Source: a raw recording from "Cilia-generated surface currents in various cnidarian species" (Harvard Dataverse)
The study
Live cnidarians of many groups (corals, anemones, corallimorpharians, zoanthids, octocorals, hydrozoans, scyphozoans, cubozoans and a staurozoan) were filmed after a concentrated suspension of fluorescent beads was applied, to look for water movement along the body surface and any part cilia play in it. There are usually three specimens or colonies per species, with no recorded treatments or controls.

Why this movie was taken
It is one of three colony recordings of this lace coral, a branching calcified hydrozoan colony, in the species survey. Beads are 63-75 µm; when they were applied is not recorded. Magnified colour-camera video under red fluorescence lighting: beads are bright dots, clumps or clouds, and discs when out of focus. Cilia are not labelled and no tissue stain is recorded. Other objects may be substrate, dish or tools; the round black border is the edge of the optics. Orientation and scale are unknown, and glow enlarges beads. 266 frames, 0.1001 s apart, 0.0 to 26.5 s, taking 29.97 frames/s as real time; one frame in 3 kept, shrunk 4.50x, margins cropped. Beads can also move by sinking, leftover application flow or animal movement, or stick in mucus; whole-view shifts and focus or brightness changes can come from the camera or operator.

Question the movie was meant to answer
Do beads move along the colony surface, and if so where, in what direction and how consistently?

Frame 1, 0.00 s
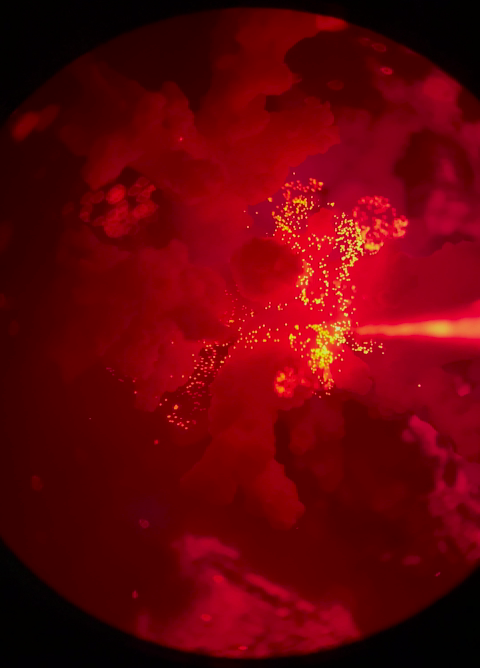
The subject is a colony of *Stylaster roseus*, a hydrozoan lace coral whose many small polyps share one branching calcium carbonate skeleton under a thin living tissue. In *Stylaster*, each feeding polyp (gastrozooid) sits in a pore ringed by slender, mouthless defensive and prey-catching polyps (dactylozooids), a unit called a cyclosystem (PMC4990279, PMC3253626), and tissue canals link the polyps so food is shared. The colony depends on water bringing prey and oxygen and removing waste. Many cnidarians help this along with beating epidermal cilia, and the beads test whether this coral's surface does so too. A ciliated surface should carry beads along repeatable paths; a surface without transport should leave them to settle, stick in mucus or drift with the flow.

At this moment the knobby, blunt-ended branches carry a fresh-looking but uneven load: dense clumps and loose strings of beads lie over the central branches, with a sparser trail leading into a neighbouring gap. Blurred clusters lie outside the focal plane, so beads occupy several depths. A bright tapered object ends beside the densest load, probably the applicator, so this pattern may simply record delivery. I cannot make out extended polyps, and one frame cannot show whether any bead is being transported.

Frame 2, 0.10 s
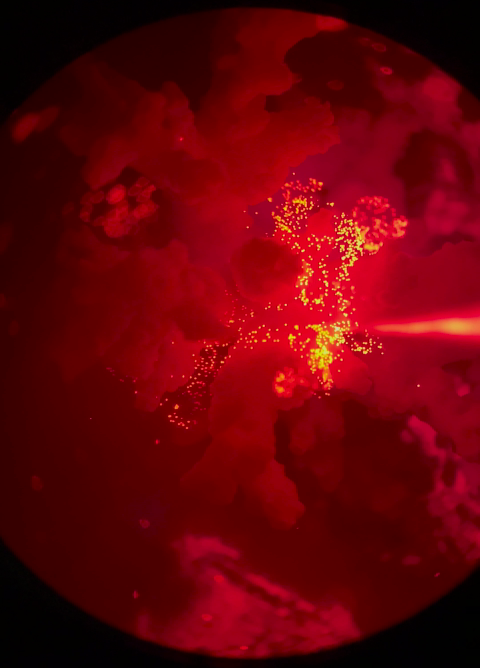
The colony surface is holding its bead load in place while the tapered object pulls back from it. The tip retreats along its own axis, away from the densest clump. This supports the earlier reading that it is the applicator, just finishing delivery, although no bead release is seen here. The clumps and strings on the central branches keep their arrangement, and the beads beside the tip are not visibly drawn after it. A few look newly exposed there, most likely because the bright tip no longer masks them.

Beads that stay put while a tool moves nearby have probably settled on the tissue or caught in mucus. This does not yet argue against ciliary transport: in other corals, cilia-driven surface flow is typically below about a millimetre per second, so a tenth of a second would shift even a freely carried bead by little more than its own diameter. Any drift over the next second or so could still be leftover flow from application or withdrawal.

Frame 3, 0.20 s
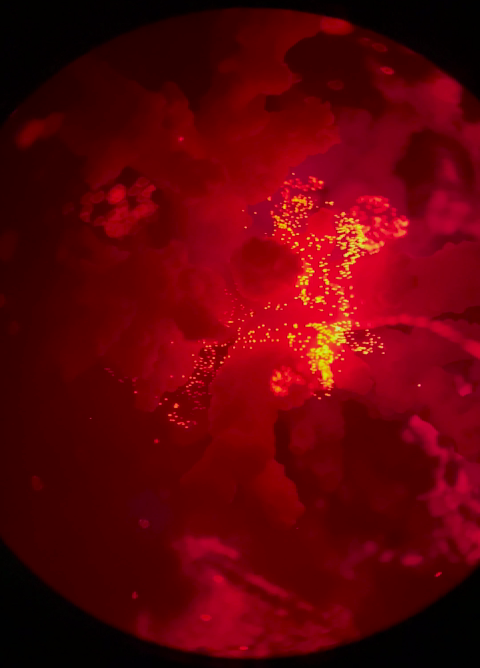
The colony is still holding its bead load: the clumps, strings and gap trail keep their arrangement, so no bead has yet been carried along the tissue. Beads over the central and upper branches now look like short dashes drawn out in roughly one direction, but this is not ciliary transport. The dashes leave almost no net displacement, and cilia would probably drive beads along paths that follow the local surface, too slowly to streak them within one exposure. They are also local: beads on the arm toward the gap, in the gap trail and an isolated bead beyond the load mostly stay compact. That does not fit a jolt to the whole dish or camera. The withdrawing tool probably shook the beads nearest it for an instant.

The straight, bright applicator shape is gone, and a dimmer, curved band runs from the same place. This may be the tool swinging away, or a branch edge it had been hiding. Either way, the beads beside it did not follow, which strengthens the case that they are resting on tissue or held in mucus. I still see no polyp response.

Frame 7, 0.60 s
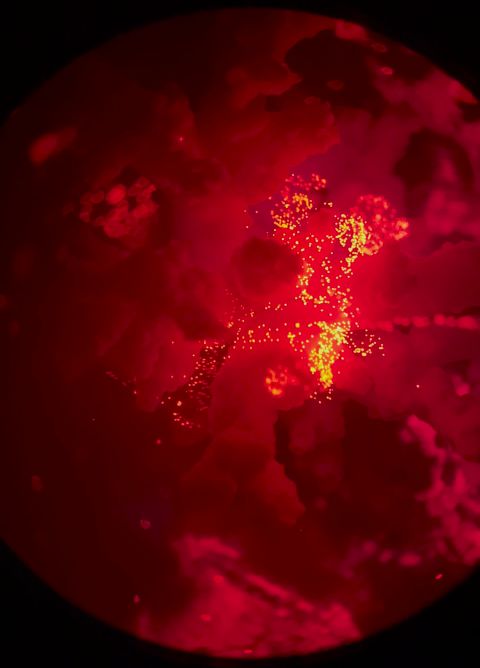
The colony is still holding most of its beads, and nothing is yet being carried along the branches in a consistent direction. The dashes have shrunk back to points with the main clumps and gap trail almost unchanged, which supports a momentary disturbance rather than surface transport.

The curved band beside the densest load has straightened into a line of blurred lumps while the branches stayed put. This corrects my earlier suggestion of a branch edge. A rigid tool swinging away also fits poorly; more likely it is a flexible strand of mucus or bead suspension trailing from the withdrawn applicator and moved by its wake. A colony polyp is less likely, because the strand appeared where the tool had been.

Some out-of-focus material shifts relative to the branches: a blurred cluster near the dense load creeps one way, and an isolated blurred body near the edge moves another. They are probably suspended in water stirred during application, so their motion says little about cilia.

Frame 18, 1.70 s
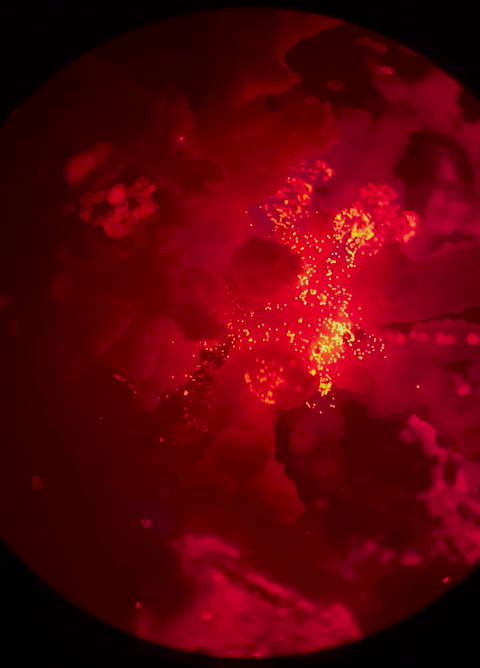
The colony's bead load is starting to loosen, but unevenly, which looks more like settling in leftover flow than ciliary transport. On the central branches many beads shift by less than a bead width, but about two in five move farther, most of them in a string that streams along its branch into the larger upper clump. The densest load thins as a tail of beads slips past its lower branch edge, the upper clumps stretch and soften, and the gap trail dims and blurs. The blurring probably means beads are sinking below the focal plane into spaces between branches. One compact knot from that trail instead moves along the branch edge toward the centre.

Directions disagree. The blurred cluster beside the dense load opens into a wider group and drifts away from it, while beads on the arm toward the gap edge outward. The isolated blurred body at the periphery moves toward the colony's centre. Such opposing drift suggests stirred water swirling around the skeleton, though local surface currents remain possible. My earlier view that the clumps were resting or mucus-bound holds only for part of the load. No polyp capture is evident.

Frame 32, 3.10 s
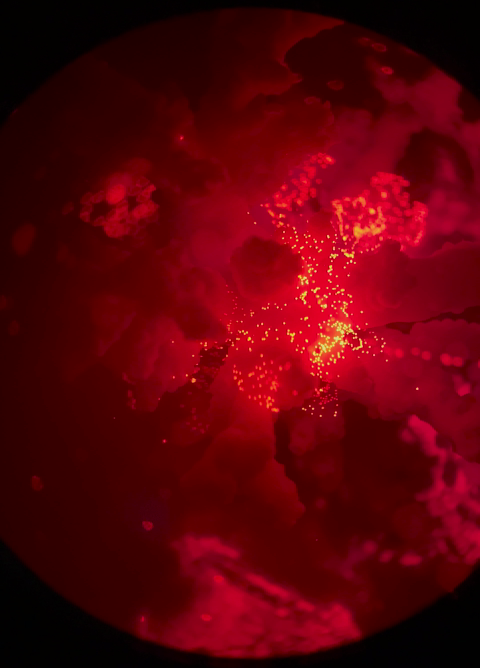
The colony is shedding the loose part of its bead load into the spaces between branches, while the tissue of the central branches holds much of the rest. The tail below the densest clump drops into its gap, scattering and dimming within about a second. The two upper clumps spread outward and blur, the string of beads beside the larger one keeps feeding into it, and the gap trail fades further. Beads over the rounded knob beside the dense load also fan out but look slightly sharper, probably because they are sinking toward the focal plane.

This outward spread on several flanks, with changes in focus, fits sinking and slumping better than a single stirred swirl, so it weakens my earlier swirling explanation. Some residual flow remains: the first blurred body has reached the fixed peripheral cluster and passes over it, another drifts inward behind, and the strand of lumps tilts. Ciliary currents toward the branch edges could look similar. About two in five beads on the central branches still shift more than their own width, but neighbouring branches move them in different directions, and they move more slowly than before. Beads on the arm toward the gap do share a slight outward creep. Cilia-driven transport remains unproven.

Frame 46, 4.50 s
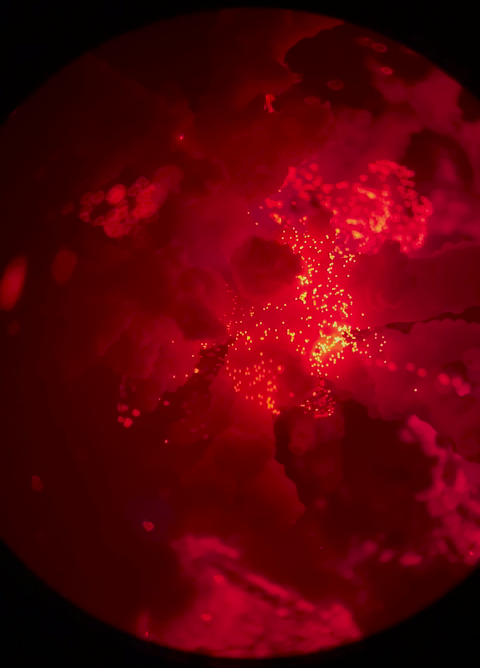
The central tissue holds most of its beads without a shared drift, and they move less than before, while loose material around it keeps moving, so surface transport remains unproven. Above the held beads, the two upper clumps soften into large discs and nearly join, as the free end of one draws back and the other widens toward it. This corrects my picture of simple outward spread: the clumps are probably slumping deeper in weak flow, perhaps bound by mucus. Beads on the arm toward the gap keep creeping outward, about two thirds of them in that direction and few the other way.

Across the gap, a loose row of beads that already lay along a branch's far edge slides around its tip and leaves it, growing blurred as it goes. Those beads are therefore coming off that branch, not arriving from the gap trail. The tail below the densest load bunches and blurs again, and beads on the nearby knob soften, which fits changing depth.

At the periphery, another blurred body enters beside one already drifting inward. Such inflow could be cilia-entrained, but leftover application flow is more likely while beads on the tissue barely move. The strand of lumps also shifts sideways.

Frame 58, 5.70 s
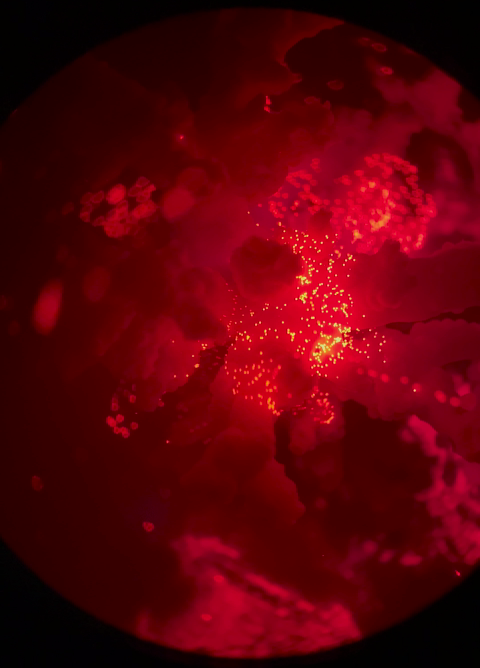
The colony still holds the beads on its central branches, while the water around it carries loose material in a more clearly shared flow. The two blurred peripheral bodies travel inward side by side, at nearly the same speed, about ten bead-glow widths per second, and with nearly constant spacing. A blurred cluster nearby keeps its arrangement, probably settled or stuck. The fainter body now parting from its inner side is the one that approached from the periphery at the start: it has crossed over the cluster and goes on toward the branches at about half its former speed. Parallel motion over many bead widths, against a nearly motionless tissue load, fits bulk flow better than cilia at the surface.

Across the gap, the blurred group beside the branch edge grows and creeps outward, away from the centre. Opposite headings probably reflect return flow at different depths around the skeleton, so I was too quick to favour sinking over swirling; both likely act. The upper clumps separate again, the larger one rounding out, which makes a mucus bond between them less likely. The strand of lumps tilts further, and the tail below the densest clump gains a sharper edge, perhaps where beads enter focus.

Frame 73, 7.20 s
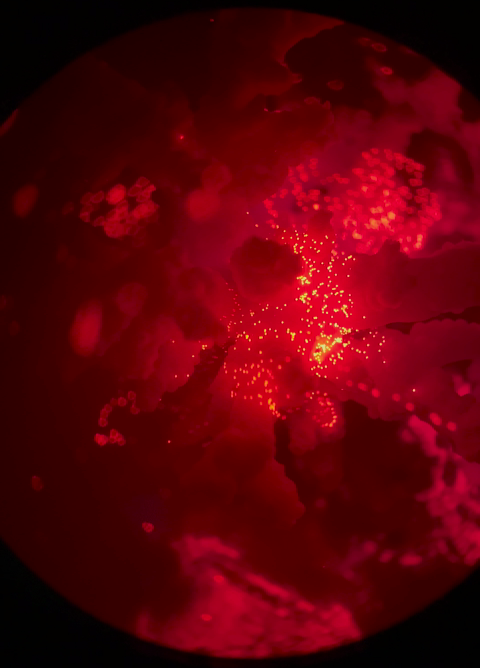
The water around the colony keeps streaming inward on one flank at a steady rate, while the central branch tissue still holds its beads without a shared drift. The two peripheral bodies travel on side by side, the faint body beside the fixed cluster also heads inward, and a third enters behind them. Leftover application flow should fade, and no slowing is visible yet, so a sustained source such as cilia or continuing circulation in the dish becomes more plausible. But these bodies are strongly blurred, so they are probably well off the in-focus tissue, and ciliary driving remains a guess.

Across the gap, the blurred group keeps moving outward and unrolls into a curved chain. The ordered spacing hints at a mucus thread being stretched by shear, though loose beads following one branch edge could look alike. The upper clumps spread again, weakening my reading of the larger one rounding into a compact mass. The strand of lumps tilts further past a fixed bead, so it hangs free in water. I see no polyp response.

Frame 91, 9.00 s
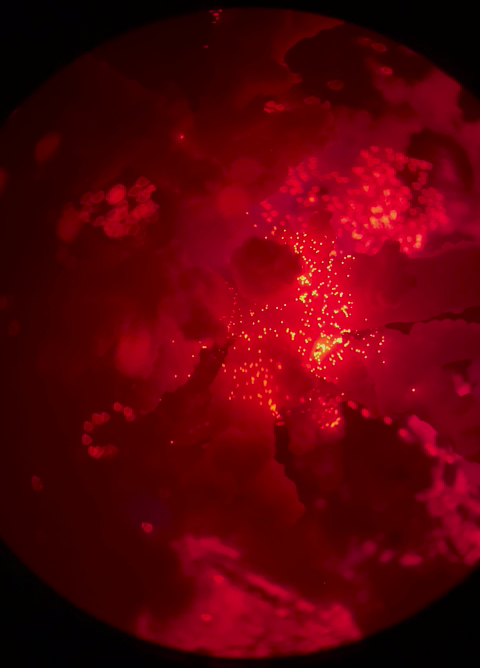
The water off the colony's flank is still streaming inward without visible slowing, while the beads on the central tissue keep their places. Three blurred bodies spread along this flank, including one newly entered behind the others, cover similar distances on roughly parallel paths. One reaches the stationary cluster without disturbing it, and the leading one passes over branch edges toward beads that stay put. The moving layer is therefore probably above the surface, out of the focal plane. The faint body beyond the cluster moves more slowly and on a different line, so speed and heading vary around the colony. Steady flow lasting this long makes a brief application pulse less convincing, but slow dish circulation and a ciliary source remain unseparated.

Across the gap, the curved chain creeps outward largely intact, which supports loose binding, perhaps by mucus. The strand of lumps swings sideways toward the tail below the densest clump. New bead groups emerge at the far edge and beside a distant branch, so suspended material is still arriving. No polyp responds visibly.

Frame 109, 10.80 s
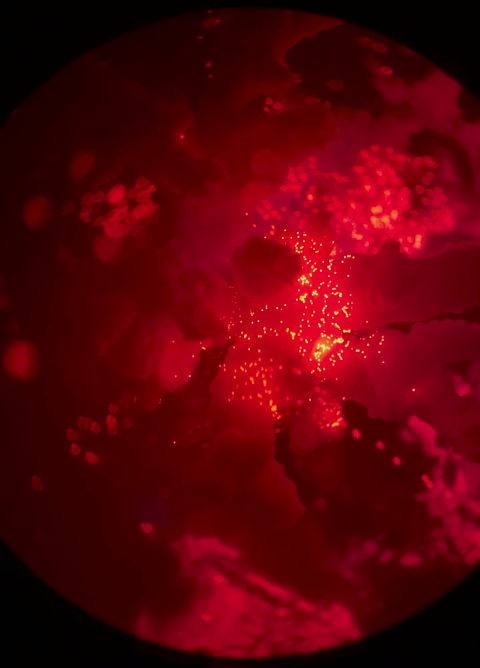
The water around the colony keeps streaming inward over one flank, while the tissue of the central branches still holds its beads. Four blurred bodies cover broadly similar distances, and another enters behind them as fast as the first ones did. The stream itself is therefore not fading, but bodies already in it lose up to a fifth of their speed as they near the branches. One passes the lower side of the fixed cluster without moving it. The leading body overlaps sharp beads that stay visible and still, supporting a current above the surface. Its speed cannot separate cilia from dish circulation. Fainter material near the upper clumps heads toward them on a different line, so the flow bends around the colony.

Across the gap, the outward-drifting chain opens and its beads scatter. That corrects my mucus-thread reading: they were probably loose beads following one stream. The strand of lumps also swings into the gap with its spacing widening, so any mucus joining it must be weak or stretchable. Beads at the far edge string out inward. Nearby flow is thus shearing suspended beads apart, but not detectably moving those on central tissue. I see no polyp response.

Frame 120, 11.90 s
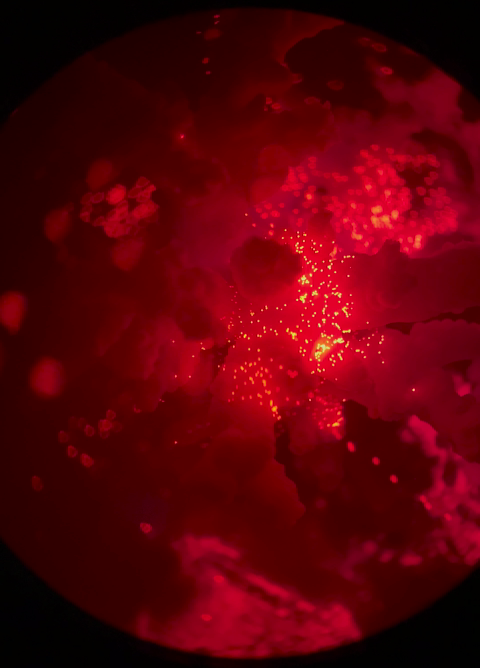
The water around this coral is now moving in opposite directions on the same flank, while the central branch tissue still holds its beads in place. The large blurred bodies keep streaming inward, joined by another entering at the periphery. The outermost established body goes noticeably farther than those passing the fixed cluster, so the stream is not uniform. The leading body's glow spreads across a dark gap, while sharp beads beneath it stay put, strengthening the case that this stream lies above the colony.

Close by, the scattered chain creeps outward much more slowly. Its beads are less blurred, so they are probably nearer the focal plane. Inward flow at one depth with outward return at another fits a circulation cell. Ciliated tissue pushing water outward could drive one, but so could a lingering dish eddy; the still tissue beads give no evidence for cilia.

The strand of lumps slides farther into its gap almost as a unit, its spacing widening only slightly. No polyp responds visibly.

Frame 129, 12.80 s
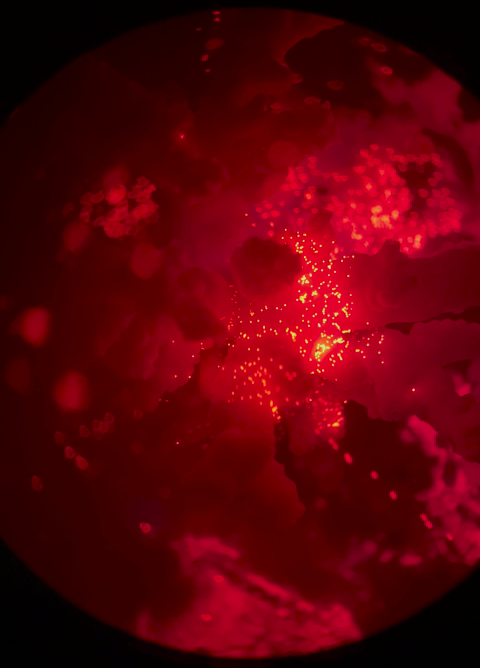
The water above the colony keeps streaming inward over one flank without visible slowing, while the central branch tissue still holds its beads. The blurred bodies travel on parallel paths, and a faint newcomer enters behind them. Those at the outer edge again move somewhat farther than those passing the fixed cluster. The leading body's diffuse glow clears the dark gap, so the branch edge there reappears, and spreads onto the next knob. The sharp beads beneath keep their arrangement, so this current is reaching the central area without detectably moving beads on the tissue.

Below this stream, the scattered chain still creeps outward, so the opposing flow persists. That fits a circulation cell, but not its cause.

The strand of lumps moves deeper across its gap, widening slightly, as another lump appears at its upper end beside the tail below the densest clump. The strand is probably a file of beads carried past that edge, though weak mucus could still link them. No polyp visibly responds.

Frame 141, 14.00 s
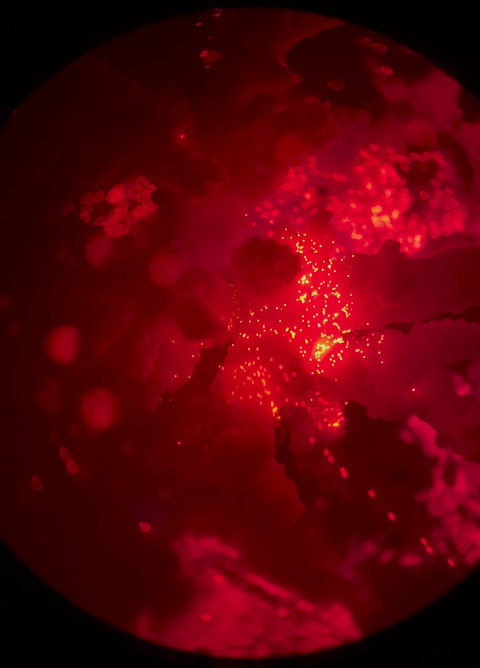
The current over the colony keeps carrying blurred bodies inward, while the central branch tissue still holds its sharp beads without a shared drift. The stream is now clearly uneven: the bodies at the outer edge go nearly twice as far as the one closest to the colony's upper central branches. It may slow or turn near the skeleton, although height above it could also explain the difference. The leading body's glow has moved onto the central knob, still without disturbing the beads there.

One inward-moving body crosses the line of sight of the scattered chain and masks part of it, while the chain's exposed beads keep creeping outward. This strengthens the case for opposing flow at different depths, but still does not identify cilia as its cause.

The strand of lumps advances across its gap, its far end fastest, and another lump joins behind. That favours separate beads accelerating as they leave the branch edge over a stretching mucus thread. No polyp visibly responds.

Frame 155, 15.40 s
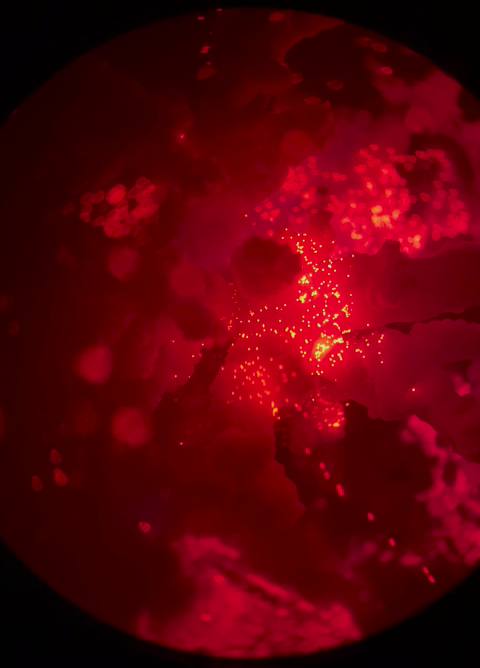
The water over the colony keeps its graded inward flow. The blurred bodies travel on parallel paths without obvious slowing, and those on the outer side again outpace the pair nearest the upper central branches. Beneath them, two beads of the scattered chain separate as they creep outward, while a neighbouring bead stays put, probably settled. The return flow therefore does not move everything near it.

The central branch tissue still holds its beads, but one isolated, sharply focused bead below the stream shifts steadily inward by about its own width or less, while sharp beads nearby stay still. It may be rolling under the overlying current, or cilia may be nudging it; one bead moving this little cannot decide.

The strand of lumps moves sideways across its gap, its far end more than twice as fast as the end beside the branch, and the farthest lump leaves the view. Slow flow beside the skeleton and faster flow in open water would explain this gradient without surface transport. No polyp visibly responds.

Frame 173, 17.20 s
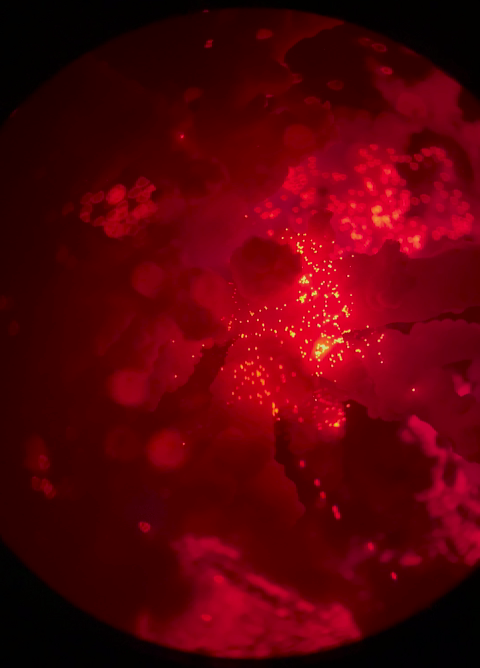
The water over the colony keeps flowing inward with the same graded pattern, and the central branch tissue still holds its sharp beads without a shared drift. The outer blurred bodies, including a newcomer at the periphery, travel roughly half again as far as the pair nearest the upper branches.

The isolated sharp bead below this stream is more informative. It keeps creeping inward at perhaps a tenth of the stream's speed, on a heading that does not quite match, and does not visibly speed up as a blurred body crosses over it. Slow near-surface flow, rolling or ciliary transport could all do this, but its still neighbours argue against a surface-wide ciliary current.

Two beads of the scattered chain move outward toward the stationary one, so they now close up instead of dispersing; the return flow continues past a bead that is probably stuck. The file of lumps keeps shearing, its far end fastest, and its farthest pair leaves the view. No polyp visibly responds.

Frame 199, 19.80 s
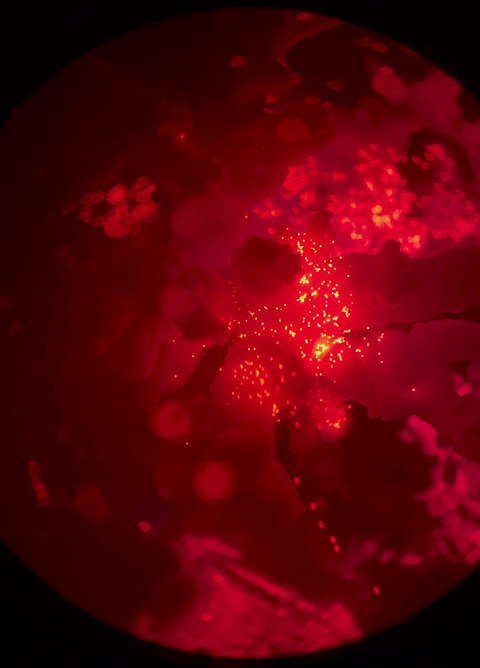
The water over the colony keeps streaming inward on the flank without visible slowing, and the central branch tissue still holds its sharp beads. The flow remains graded: the outermost newcomer covers about twice the distance of a body near the upper branches, on a steeper line. At the far upper margin, a less blurred body heads toward this flank on a different line. Headings that turn around the colony would fit a broad, slow eddy in the dish, though ciliary driving elsewhere on the colony is not excluded.

On the arm that leads to the gap, beads edge outward, against the stream passing above: about half shift detectably that way, on average a quarter of a bead width, and almost none the other way. Rolling down the branch or weak surface transport could each do this. The isolated sharp bead gains only about its own width over 2.6 s, roughly a twentieth of the stream's speed, and does not jump as a blurred body passes over it. That crawl is slow for free ciliary carriage, but it holds the same pace as before, which suits slow near-surface flow or rolling better than a bead catching and slipping.

Along the gap, the file of lumps keeps stretching, its far end moving more than twice as fast as the end beside the branch, and the farthest lump leaves view. This again fits water shear. No polyp visibly responds.

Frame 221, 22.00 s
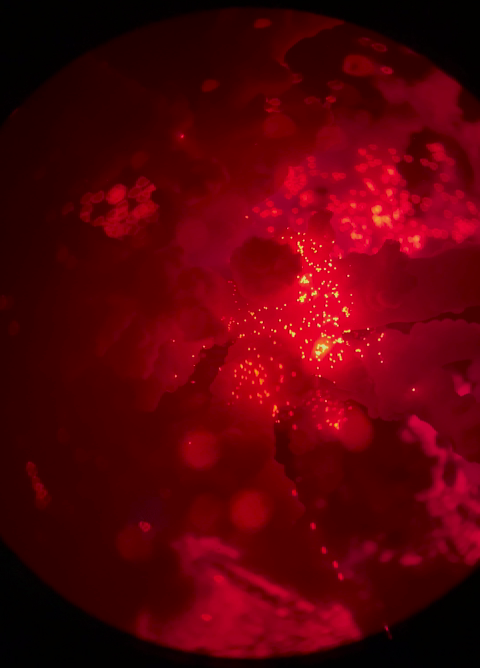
The water around the colony appears to be turning as one broad circulation, while the central branch tissue still holds its sharp beads. Above the upper clumps, a blurred body drifts outward; bodies farther around the margin sweep past the top of the colony and turn down its flank, where the established stream continues, its outermost body again going about half again as far as the one nearest the branches. The leading body's glow now slides off the knob beside the densest load and out over the neighbouring gap, leaving the knob's beads in place.

My "inward" stream is therefore better described as flow passing over the colony than as water drawn to its surface. This favours dish circulation over ciliary intake, though the driver itself remains unseen.

A blurred body now overlies the isolated sharp bead, which still creeps only about its own width, at its earlier pace, so the passing stream is not what sets its speed. The file of lumps keeps shearing, its far end moving roughly three times as fast as the branch end. No polyp visibly responds.

